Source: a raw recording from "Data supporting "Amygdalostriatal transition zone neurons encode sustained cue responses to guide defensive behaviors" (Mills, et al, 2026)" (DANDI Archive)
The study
The authors image calcium in Drd1a- or Drd2-expressing neurons of the amygdalostriatal transition zone (ASt), between the amygdala and the tail of the striatum, in freely moving mice during a reward-tone/shock-tone task or contextual fear conditioning. They ask how these neurons represent threat and reward cues and how this relates to defensive behaviour.

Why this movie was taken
It is one of many recordings, not chosen for its content: imaged trial 23 of 30 from male Drd1a-Cre mouse K054, an unpaired control whose tones do not predict reward or shock. The tone is the control counterpart of the reward tone, on from 8.9 s (nominally 10 s). Shock or reward deliveries are not logged; no reward-port entry was detected. Tracked speed was highest at about 14-17 s and 24-25 s. One-photon head-mounted Miniscope; indicator not named, brighter when a neuron is active. Left: fluorescence, mostly out-of-focus glow. Right: change from each pixel's baseline (30th percentile of the clip), smoothed, diffuse background subtracted; active cells are bright spots, paired light/dark edges residual motion. Motion-corrected, cropped, enlarged; 3 raw frames averaged per frame, about 0.2 s apart, 0 to 28.07 s. Scale unknown; bleaching not corrected; view may be rotated or mirrored.

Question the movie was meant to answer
Which cells change in brightness, when and for how long, and does any change relate to the tone or to movement?

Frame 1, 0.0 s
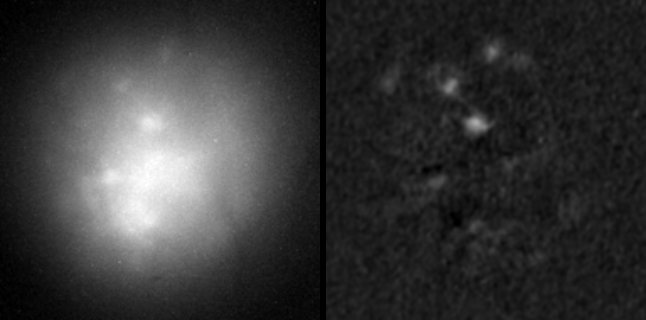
The movie follows Drd1a-expressing neurons of the amygdalostriatal transition zone, probably mostly GABAergic projection neurons resembling direct-pathway striatal cells. In other striatal work such neurons sit hyperpolarised and fire sparsely, spiking when convergent cortical, thalamic or amygdalar input depolarises them, while dopamine acting on D1 receptors raises their excitability. Spiking lets calcium in through voltage-gated channels and the indicator brightens; its signal fades over roughly a second or more as calcium is cleared, so it is a slow, indirect record of firing. This control mouse has learned no reward or shock meaning for the tone, so the trial probes whether sound alone, or movement, recruits these cells.

Almost nine seconds before the tone, activity is already present but sparse. One neuron stands clearly above its own baseline and matches a distinct bright soma in the raw fluorescence; two weaker neighbours are also raised, with a few fainter candidates, while most of the field is quiet. These cells may have fired just before or at the start of the clip, independently of the tone, although uncorrected bleaching could also lift early frames. The light and dark pairs in the densely glowing region fit residual tissue motion rather than firing.

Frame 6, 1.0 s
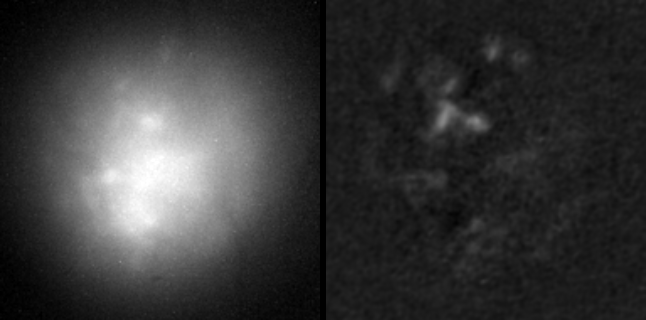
A second neuron beside the brightest cell has probably begun firing, while the cells active at the start wind down. The newcomer is barely above baseline at 0.6 s, then brightens through 0.8 s and is still rising at 1.0 s, as expected when a burst of spikes lets in calcium faster than it is cleared. Its signal is elongated and reaches toward its neighbour, so it may include a proximal dendrite or a second overlapping cell. A dark strip has also appeared nearby, so some tissue shift may contribute, but the original soma stays in place, which argues against that cell simply having moved.

The original neuron and its weaker neighbour fade gradually over the same second, which fits calcium clearance after earlier firing better than bleaching, since the field does not dim together. This staggered activity precedes the tone by almost eight seconds, so the tone cannot have caused it.

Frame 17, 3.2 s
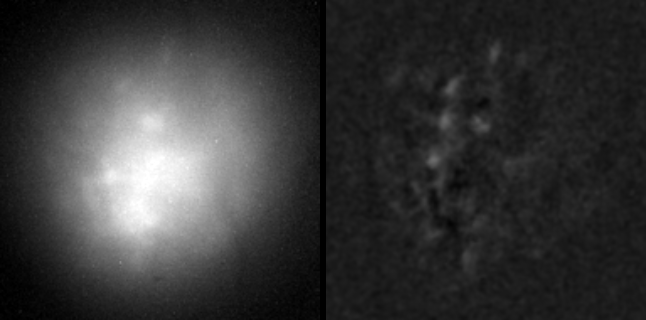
Both neighbouring neurons are now returning toward baseline, so this early bout is ending well before the tone, while another neuron probably starts. The newcomer peaks around 1.4 s, then falls steadily as calcium is pumped out and its indicator releases calcium. Its extension toward the neighbour fades first, leaving a compact spot; that could reflect faster clearance in a thin proximal dendrite, though a second overlapping cell remains possible. The original soma fades more slowly, holding much of its signal until about 2.4 s before dropping by 2.8 s, so a few further spikes may have slowed its decline. The weaker cells farther away also dim, at their own rates.

At 3.2 s a compact spot appears abruptly below the pair, as a burst of spikes in a third neuron would make it. The tissue slips at the same moment, which accounts for the new dark patches, but the slip is less than a tenth of a soma width and the spot has no matching dark edge, so displacement alone explains it poorly. The streak above lies over a neuron already raised at the start and has hardly gained yet.

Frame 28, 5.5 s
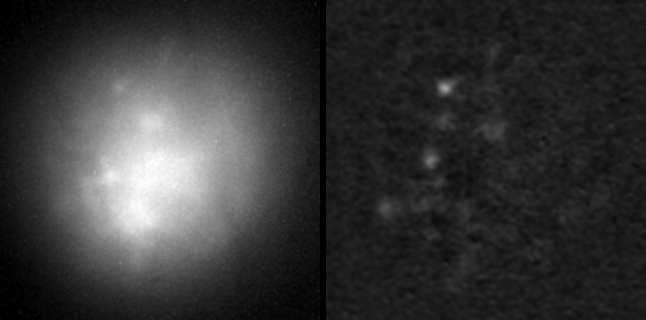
A new, staggered bout of firing is under way, still more than three seconds before the tone. The neuron below the earlier pair brightens sharply to a peak at 3.6 s, then loses half its signal in about 1.6 s and is still fading at 5.5 s, as expected for a spike burst followed by calcium clearance. A neuron above the pair follows about half a second later, is brightest around 4.0-4.4 s and fades at a similar rate; its soma emerges in the raw fluorescence. It sits where one of the weaker cells was raised at the start of the clip, so this is probably the same neuron firing again. Its short side extension may be a proximal dendrite or an overlapping process. A weaker patch at the edge of the dense region becomes clear by 4.4 s and lasts, perhaps a deeper, defocused cell.

The tissue also shifts by about a twentieth of a soma width from 3.2 s and settles by about 5.5 s, making dark patches that fade while the compact signals outlast them. Tracked movement rises slightly around 2.8-4.2 s, so spontaneous and movement-related input both remain possible.

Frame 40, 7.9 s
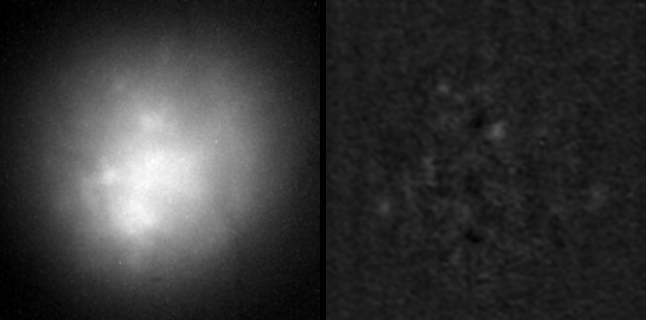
The second bout is winding down as calcium clears, leaving the population nearly quiet about a second before the tone. The neuron above the earlier pair fades until 7.1 s, then drops to a faint remnant. The neuron below the pair declines alongside it and is barely distinguishable by 7.5 s. Their gradual decay fits little or no new firing, while the weak cell at the far edge dims more slowly.

One source behaves differently: a broad, dim patch across from the upper neuron condenses into a compact spot by 6.3 s and persists to 7.9 s. A neuron may be firing there weakly, though a focus shift could also sharpen it. The dark patch that forms beside it from about 7.3 s lies on the neuron that was brightest at the start. That cell has been dimming since 0 s and is now passing below the baseline used for this clip, so the patch marks a cell falling quiet; the tissue is not displaced at 7.5-7.9 s. Brief light and dark features at 7.1 s elsewhere do look like motion. The few residual signals must be discounted when judging any tone response.

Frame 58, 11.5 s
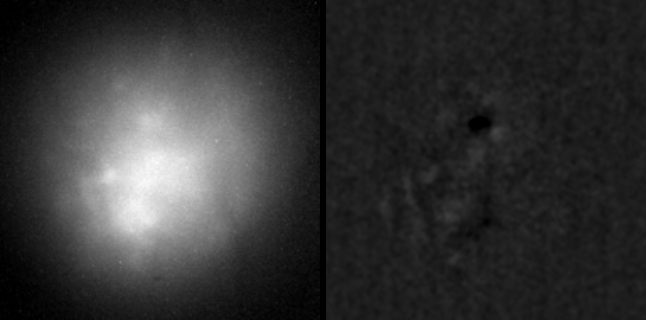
The tone begins at 8.9 s, yet no neuron shows a clear, sustained rise in the first 2.6 s; no site gains even a fifth of what the neuron below the pair gained at 3.2-3.6 s. A weak or delayed response remains possible. The upper neuron's remnant flickers at 8.9-9.1 s together with a small tissue shift and then fades, fitting continued clearance rather than a new burst. By 11.5 s faint, diffuse patches appear in the dense region, too weak to distinguish firing from defocused glow.

The main change is a continuing loss of signal in the neuron that was brightest at the start. Its soma is now a compact dark patch, although the body remains visible in the raw fluorescence. The cell has been dimming since 0 s, and it falls no faster in the first three seconds of the tone than in the three seconds before it, so the tone did not visibly deepen the decline. The simplest reading is a neuron whose firing has lapsed settling toward its quiet level. It looks dark because a baseline taken from a clip in which the cell is often active lies above that level, not because it has been shown to be inhibited.

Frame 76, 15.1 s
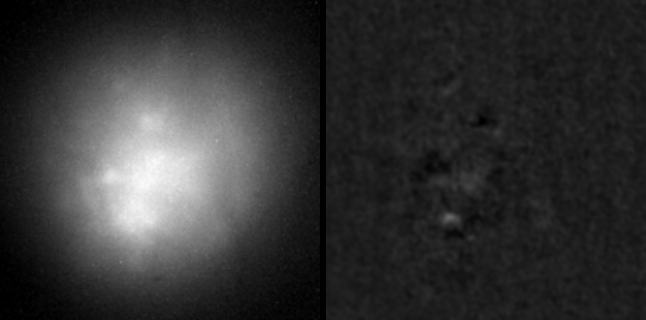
The neuron that had gone quiet probably resumes firing at the very end of this interval. Its soma dims to a floor by about 12 s and stays level there through 14.5 s, then the dark patch nearly disappears by 15.1 s as the same body brightens in the raw fluorescence. A slow fall to a floor followed by a quick recovery fits calcium clearance during a firing lapse, then renewed influx through voltage-gated channels. The recovery comes about six seconds into the tone and within about a second of a rise in tracked movement, so movement-related input is the likelier trigger. The movement is modest, so it need not be running.

In the dense region, a diffuse patch present by 12.1 s condenses into a compact spot by 13.9 s and persists. A neuron may be active there, starting before the movement, but its dark lower edge suggests displacement or refocusing contributes. Other light and dark patches, strongest at 12.7-13.3 s, match a tissue shift. A thin streak appears at 13.5 s and fades over about a second as the tissue settles; it may be a neurite, but cannot be assigned.

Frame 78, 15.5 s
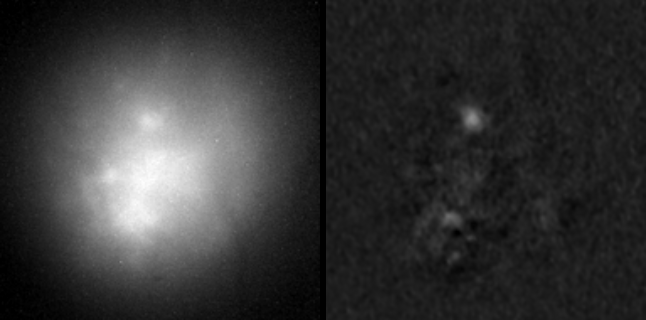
The neuron that had gone quiet is now probably firing a burst, which strengthens the reading of resumed activity. Its soma passes from a dark remnant at 15.1 s to clearly above baseline at 15.3 s and brighter still at 15.5 s, while the matching body brightens in the raw fluorescence. So fast a rise fits several closely spaced spikes opening voltage-gated calcium channels faster than pumps can clear the calcium. The signal fills a compact, round soma with no comparable dark partner, so displacement alone explains it poorly, although fading dark patches elsewhere show that tissue position or focus also changed. The soma lies where the brightest cell was at the start of the clip, so the same neuron is being recruited again.

The spot in the dense region holds steady, so the two sources are not rising together; other faint patches are too weak to call firing. The burst begins over six seconds into the tone, soon after tracked movement increases, so movement-related input is more plausible than a tone-onset response, but one trial cannot exclude a delayed sound effect or spontaneous firing.

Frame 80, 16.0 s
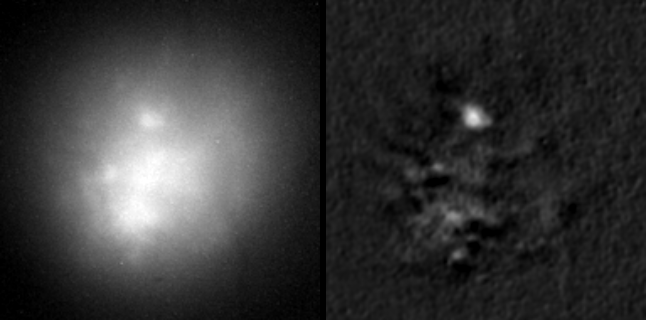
The neuron that began its burst near 15.1 s is probably still firing, because its soma keeps brightening through 15.8 and 16.0 s without a plateau. A rise lasting nearly a second suggests that repeated spikes keep admitting calcium faster than it is cleared, although slow indicator kinetics could stretch a shorter burst. A small lobe grows from one side of the soma; it may be a proximal dendrite filling with calcium, or a second overlapping cell.

Tissue displacement is also increasing, to roughly a tenth of a soma width. Paired light and dark patches deepen together across the dense region, as expected from slight brain or head movement while tracked movement is at its highest for this trial. The small new spots there, and the modest gain in the earlier dense-region spot, therefore cannot be called firing. The active soma gains several times more signal than so small a shift produces anywhere else, so real activity dominates there. Movement and the late tone overlap, so the trigger remains unresolved.

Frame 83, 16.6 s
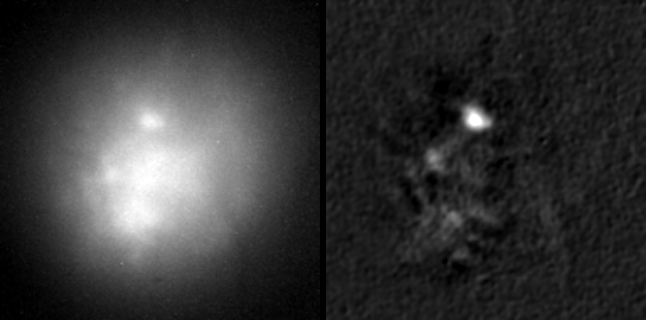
The bursting neuron is still gaining calcium, about 1.5 s after its rise began, so it has probably kept spiking or fired further bursts. Its soma brightens clearly through 16.4 s and changes little by 16.6 s, which suggests influx is nearing balance with clearance; the raw fluorescence, which is not saturated there, levels off as well. The side lobe strengthens with the soma, as a calcium-filled proximal dendrite would, but an overlapping cell remains possible.

Meanwhile, the paired light and dark patches in the dense region fade, suggesting that tissue is settling back. The soma holds its gain as they weaken, so displacement explains it poorly.

A second neuron is probably joining: a rounded patch emerges at 16.4 s and strengthens by 16.6 s exactly where the neuron below the early pair fired at 3.2-3.6 s. It rises as quickly as it did then, about a second after the main burst began, and it lies clear of the motion-like spot beside it. The tone and the period of tracked movement still overlap.

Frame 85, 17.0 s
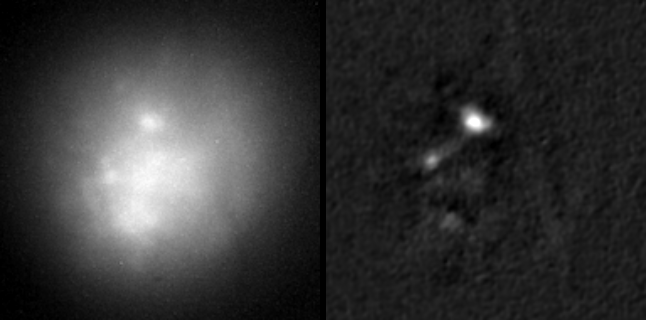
The bursting neuron has just passed its peak: its soma is brightest at 16.6 s and has lost roughly a twentieth of its rise by 17.0 s, with its lobe still filled. Spiking has probably slowed enough for clearance to begin overtaking entry.

The paired light and dark patches in the dense region nearly vanish as the tissue settles. The neuron below the early pair is left standing as a compact spot that peaks at 16.8 s and is already fading at 17.0 s, so its burst was brief. It fired alone at 3.2-3.6 s, while the bursting neuron was dimming, so it is most likely a separate neuron and not a swelling on the other's dendrite. A faint band now joins the two. It may be a neurite of either cell filling with calcium, or an overlapping process, and does not show that they are connected. The dense-region spot persists only weakly, suggesting that motion had inflated it. The tone is still on and tracked movement is only starting to decline, so the timing does not separate sound from movement.

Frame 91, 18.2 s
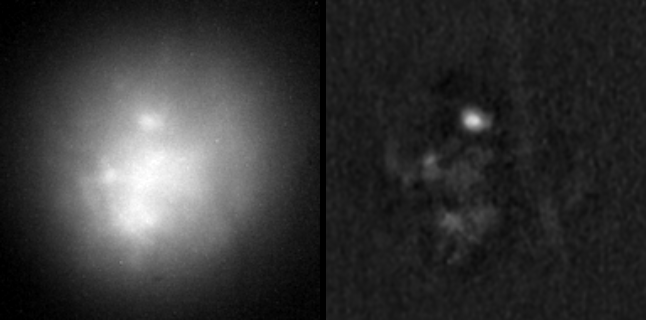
The bursting neuron has probably slowed or stopped firing, so calcium clearance now outpaces entry. Its soma dims steadily from about 16.8 s and loses its saturated core, though at 18.2 s it keeps roughly two-thirds of its rise and remains the strongest signal. The decline starts as tracked movement falls off and while the tone is nominally still on, which makes a link to movement somewhat more plausible than one to ongoing sound, although a burst can end by itself.

The second neuron clears faster, losing half its signal by about 18.2 s, close to the rate of its own earlier transient. The faint band between the two cells disappears by about 17.6 s, ahead of both somata. A thin dendrite clears calcium quickly, so this fits a neurite, but whose it is remains unknown.

From 17.8 s the dense region brightens broadly around its persistent spot. Deeper cells or neuropil may be gaining calcium, but the diffuse spread, joined by a faint curved edge at 18.2 s, comes as the tissue begins to shift again and the region sharpens, so refocusing could explain it equally well.

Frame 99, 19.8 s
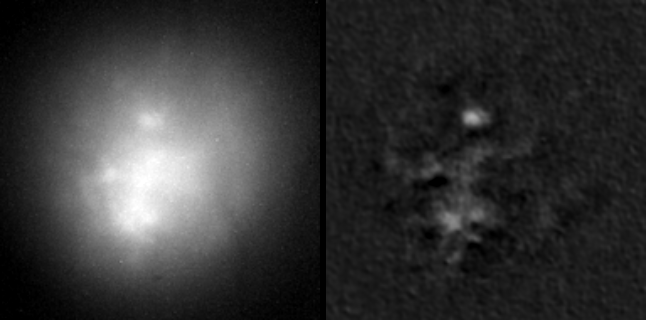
The bursting neuron keeps clearing calcium, but slowly: by 19.8 s its soma still holds about half of its rise. The smaller cells in this trial halve in about 1.4-2 s with the same indicator, so occasional further spikes probably prolong the decay, though a large calcium load can also slow clearance. Its side lobe persists as the core fades, which suggests a thick proximal dendrite or an overlapping cell.

The second neuron finishes its transient and is almost back at baseline. The light and dark pair that sharpens nearby from about 19.2 s lies on the edge of a steadily bright body in the raw fluorescence, beside the cell and not on it, so it marks tissue shift and says nothing against that cell's firing.

The dense region meanwhile gains signal gradually, with diffuse bands between it and the soma. Deeper neurons or neuropil may be slowly accumulating calcium, but the ramp grows in step with a tissue shift and a sharpening of focus, although the mouse is almost still, so a change of head position could explain much of it.

The tone nominally ends near 18.9 s without an abrupt response.

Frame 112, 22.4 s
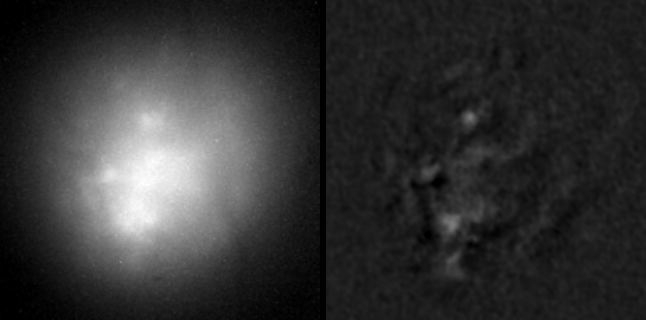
The neurons active late in the tone are quieting, with no new burst in the three and a half seconds after its nominal end. The bursting neuron's soma dims smoothly, and its side lobe all but vanishes by 22.4 s, leaving a small round core. Its signal has now been falling for more than five seconds, far longer than the smaller cells took, so tapering spikes have probably prolonged it. The lobe's earlier loss fits a dendrite, though an overlapping cell could simply have faded sooner. The second neuron is back at baseline.

The dense region's glow peaks near 20.2 s and then recedes, leaving one compact spot that also weakens. The glow rises and falls with the tissue shift, so refocusing probably accounts for much of it, though a slow rise in deeper cells or neuropil is not excluded. The light and dark pair beside the dense region persists with the same shift and is residual displacement of a steadily bright body. A weak patch beyond the dense region persists from about 21 s, too faint and too close to dark patches to call firing.

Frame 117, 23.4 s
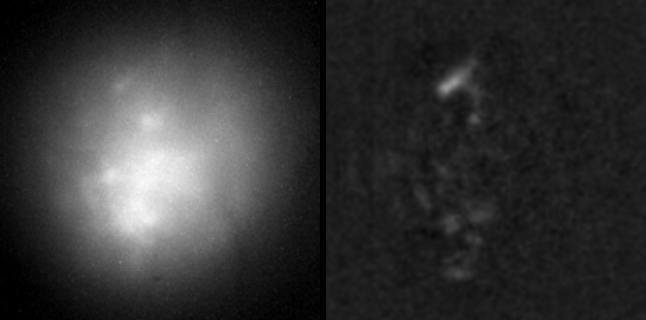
The upper neuron has probably begun firing again, nearly four seconds after the tone's nominal end and about a second before the highest tracked movement. The signal starts as a diffuse patch over the outer end of what becomes an elongated shape, visible by 22.8 s, and only from about 23.0 s does the soma end rise, steeply, to dominate by 23.4 s as a body appears in the raw fluorescence. That soma lies where the upper neuron fired around 4 s. The rise fits spikes admitting calcium faster than it is cleared. The outer part leads the soma by about half a second, which is hard to explain by a dendrite filling from a firing soma; a second, overlapping cell is at least as likely, though synaptic calcium entry or refocusing could contribute. A faint curved band toward the old burst cell may be another neurite.

The old burst cell keeps dimming, so it is not firing with them. The light and dark pair beside the dense region vanishes by about 23.0 s as the tissue settles. Tracked movement is only beginning to rise, so the firing could accompany movement onset, or be spontaneous.

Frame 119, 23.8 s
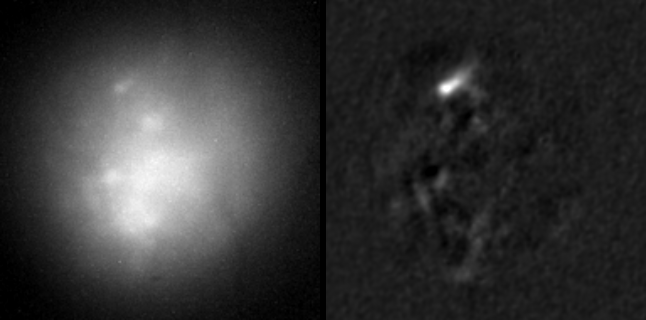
The upper neuron is probably still firing, with calcium entering faster than it is cleared. Its signal climbs steeply through 23.6 and 23.8 s and concentrates at the soma end, while the matching body brightens in the raw fluorescence. The outer taper climbs more slowly. It may be a thick dendrite, but at the neuron's earlier burst around 4 s the taper stayed far weaker relative to the soma, so an overlapping second cell is a strong alternative. The taper's steady position shows it is gaining signal rather than sliding.

Tissue displacement returns abruptly at 23.6 s: light and dark pairs appear beside the dense region and strengthen by 23.8 s, while faint patches within it rearrange. This probably reflects head or brain movement as tracked movement nears its next peak, so these features should not be counted as firing. The old burst cell's remnant becomes weak and irregular beside a new dark patch, so its final fading is mixed with displacement.

The rise began before this displacement, so the shift did not start it, and it is far too small to produce it. Firing linked to movement onset remains plausible but unproven.

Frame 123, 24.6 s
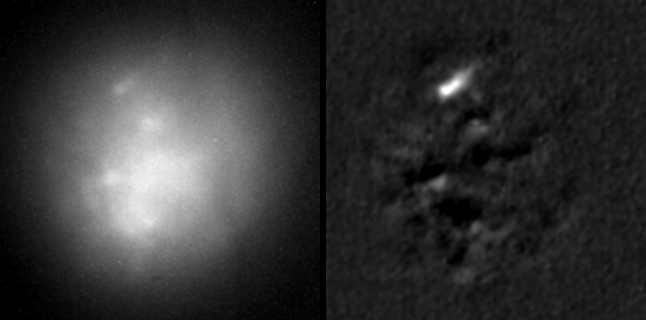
The upper neuron has probably moved from rising to holding near its peak, with calcium entry from continued spiking roughly matching clearance, although slow indicator kinetics could hide small changes. Its soma end stays level from 23.8 to 24.6 s, while the outer taper goes on brightening by about a quarter. A late, separate climb fits an overlapping second cell at least as well as calcium spreading into a dendrite.

Tissue displacement eases at 24.0 s, then builds to 24.6 s as tracked movement reaches its second peak. Dark patches deepen across the dense region, several with light edges on the same side, as a common shift of bright tissue would produce; they are not coordinated silencing. The old burst cell gains a similar light-dark pair, so its apparent rebrightening is not good evidence of new firing.

The upper neuron lacks a comparable dark partner and was bright before this larger shift. Its calcium does not climb with the growing motion, which fits firing around movement onset better than firing scaled to speed, but spontaneous activity remains possible.

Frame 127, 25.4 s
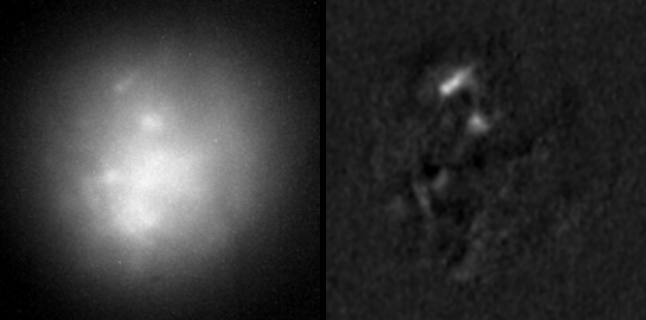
The old burst cell is probably firing again, while the upper neuron passes its peak and begins clearing calcium. The old cell's light-dark pair weakens around 25.0 s. A compact, soma-sized signal then grows quickly at the same place through 25.2 and 25.4 s, and the matching body brightens in the raw fluorescence. This rise comes as dark patches across the field fade, so renewed calcium entry is now a better reading than displacement. Refocusing as the tissue settles could still contribute.

The upper neuron's soma end dims steadily from about 24.8 s, as expected when spiking slows and clearance overtakes entry. The outer taper peaks slightly later and fades less, so the bright part of the elongated shape shifts outward, again as two overlapping sources would behave. The two main cells follow separate time courses: the upper neuron rises as tracked movement starts, the old burst cell about two seconds later, as movement declines but has not stopped. Neither fits a simple readout of speed. A narrow streak persists at the edge of the dense region beside fading motion features, so it cannot be assigned to a neurite.

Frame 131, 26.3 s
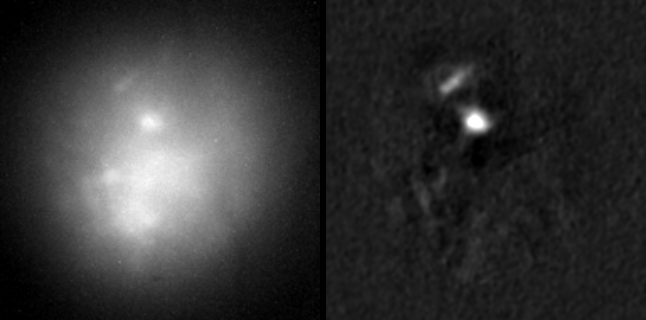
The old burst cell is now clearly in a second burst, with calcium entering faster than it is cleared for about a second. Its compact soma brightens at every step from 25.4 to 26.3 s until the core nears display saturation, and the matching body brightens in the raw fluorescence, already beyond its peak in the tone. Motion features in the dense region fade meanwhile, so displacement or refocusing is a much weaker explanation than at 25.4 s. A dark patch beneath the soma deepens, but it may partly come from background subtraction around so bright a cell. A faint thin extension from the soma may be a dendrite.

This burst starts over six seconds after the tone's nominal end, so the cell does not need ongoing sound to fire. Its two strong bursts fall near the trial's two periods of tracked movement, the first as movement is high and this one as it declines, so movement-related input remains plausible, as does spontaneous firing. The elongated signal above keeps dimming, its soma end faster than its middle, so the two cells still follow opposite courses.

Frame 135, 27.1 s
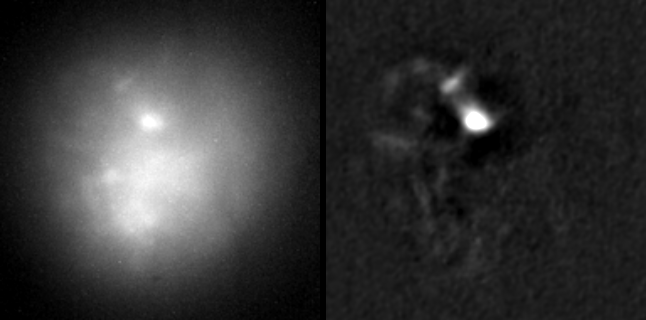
The bursting neuron reaches its peak about two seconds after its second rise began, so repeated spiking probably kept calcium entering until now. Its soma gains less with each step and its saturated core widens through 27.1 s, while the raw fluorescence also increases at the same body. A lobe on the side facing the elongated signal strengthens and nearly bridges the two by 27.1 s. It grew in proportion to the soma in the first burst too, as a proximal dendrite would, but glow from the bright soma or an overlapping cell could also close the gap, so it is not evidence that the cells are connected.

The elongated signal loses its outer taper while its middle brightens slightly from about 26.7 s. Brief renewed firing there is possible, but glow from the lobe may account for it. From 26.9 s a faint arc of two soft spots and a streak appear on the far side of these cells. The tissue barely shifts then, the streak returns to the place of the one seen briefly at 13.5 s, and one arc spot matches a cell faintly raised at the start, so calcium in weakly active cells and a neurite is more likely than displacement.

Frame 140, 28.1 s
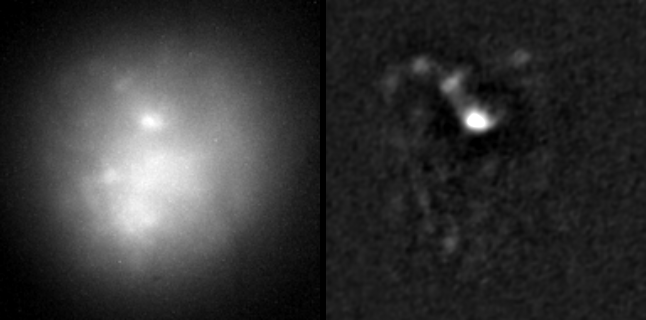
The bursting neuron has passed its peak and begun clearing calcium, about two and a half seconds after its second rise began. Its saturated core holds until about 27.3 s, then shrinks steadily to 28.1 s, so spiking has probably slowed. The bridge toward the elongated signal thins faster than the soma dims, as a proximal dendrite would. The elongated signal resumes its decline after its small late gain.

The streak fades within about a second, while the arc's two spots persist and one condenses into a compact signal, so weakly active neurons are plausible there. A small spot on the opposite side strengthens from 27.7 s at a place that was also raised when the clip began, and another emerges in the dense region, but the clip ends too soon to confirm firing. The start and the end thus appear to share several active cells.

Across the trial, no cell responded clearly at tone onset or offset. The strongest bursts fell around modest movement, yet firing while the mouse was almost still and staggered timing show no simple speed code; one trial cannot establish a link.

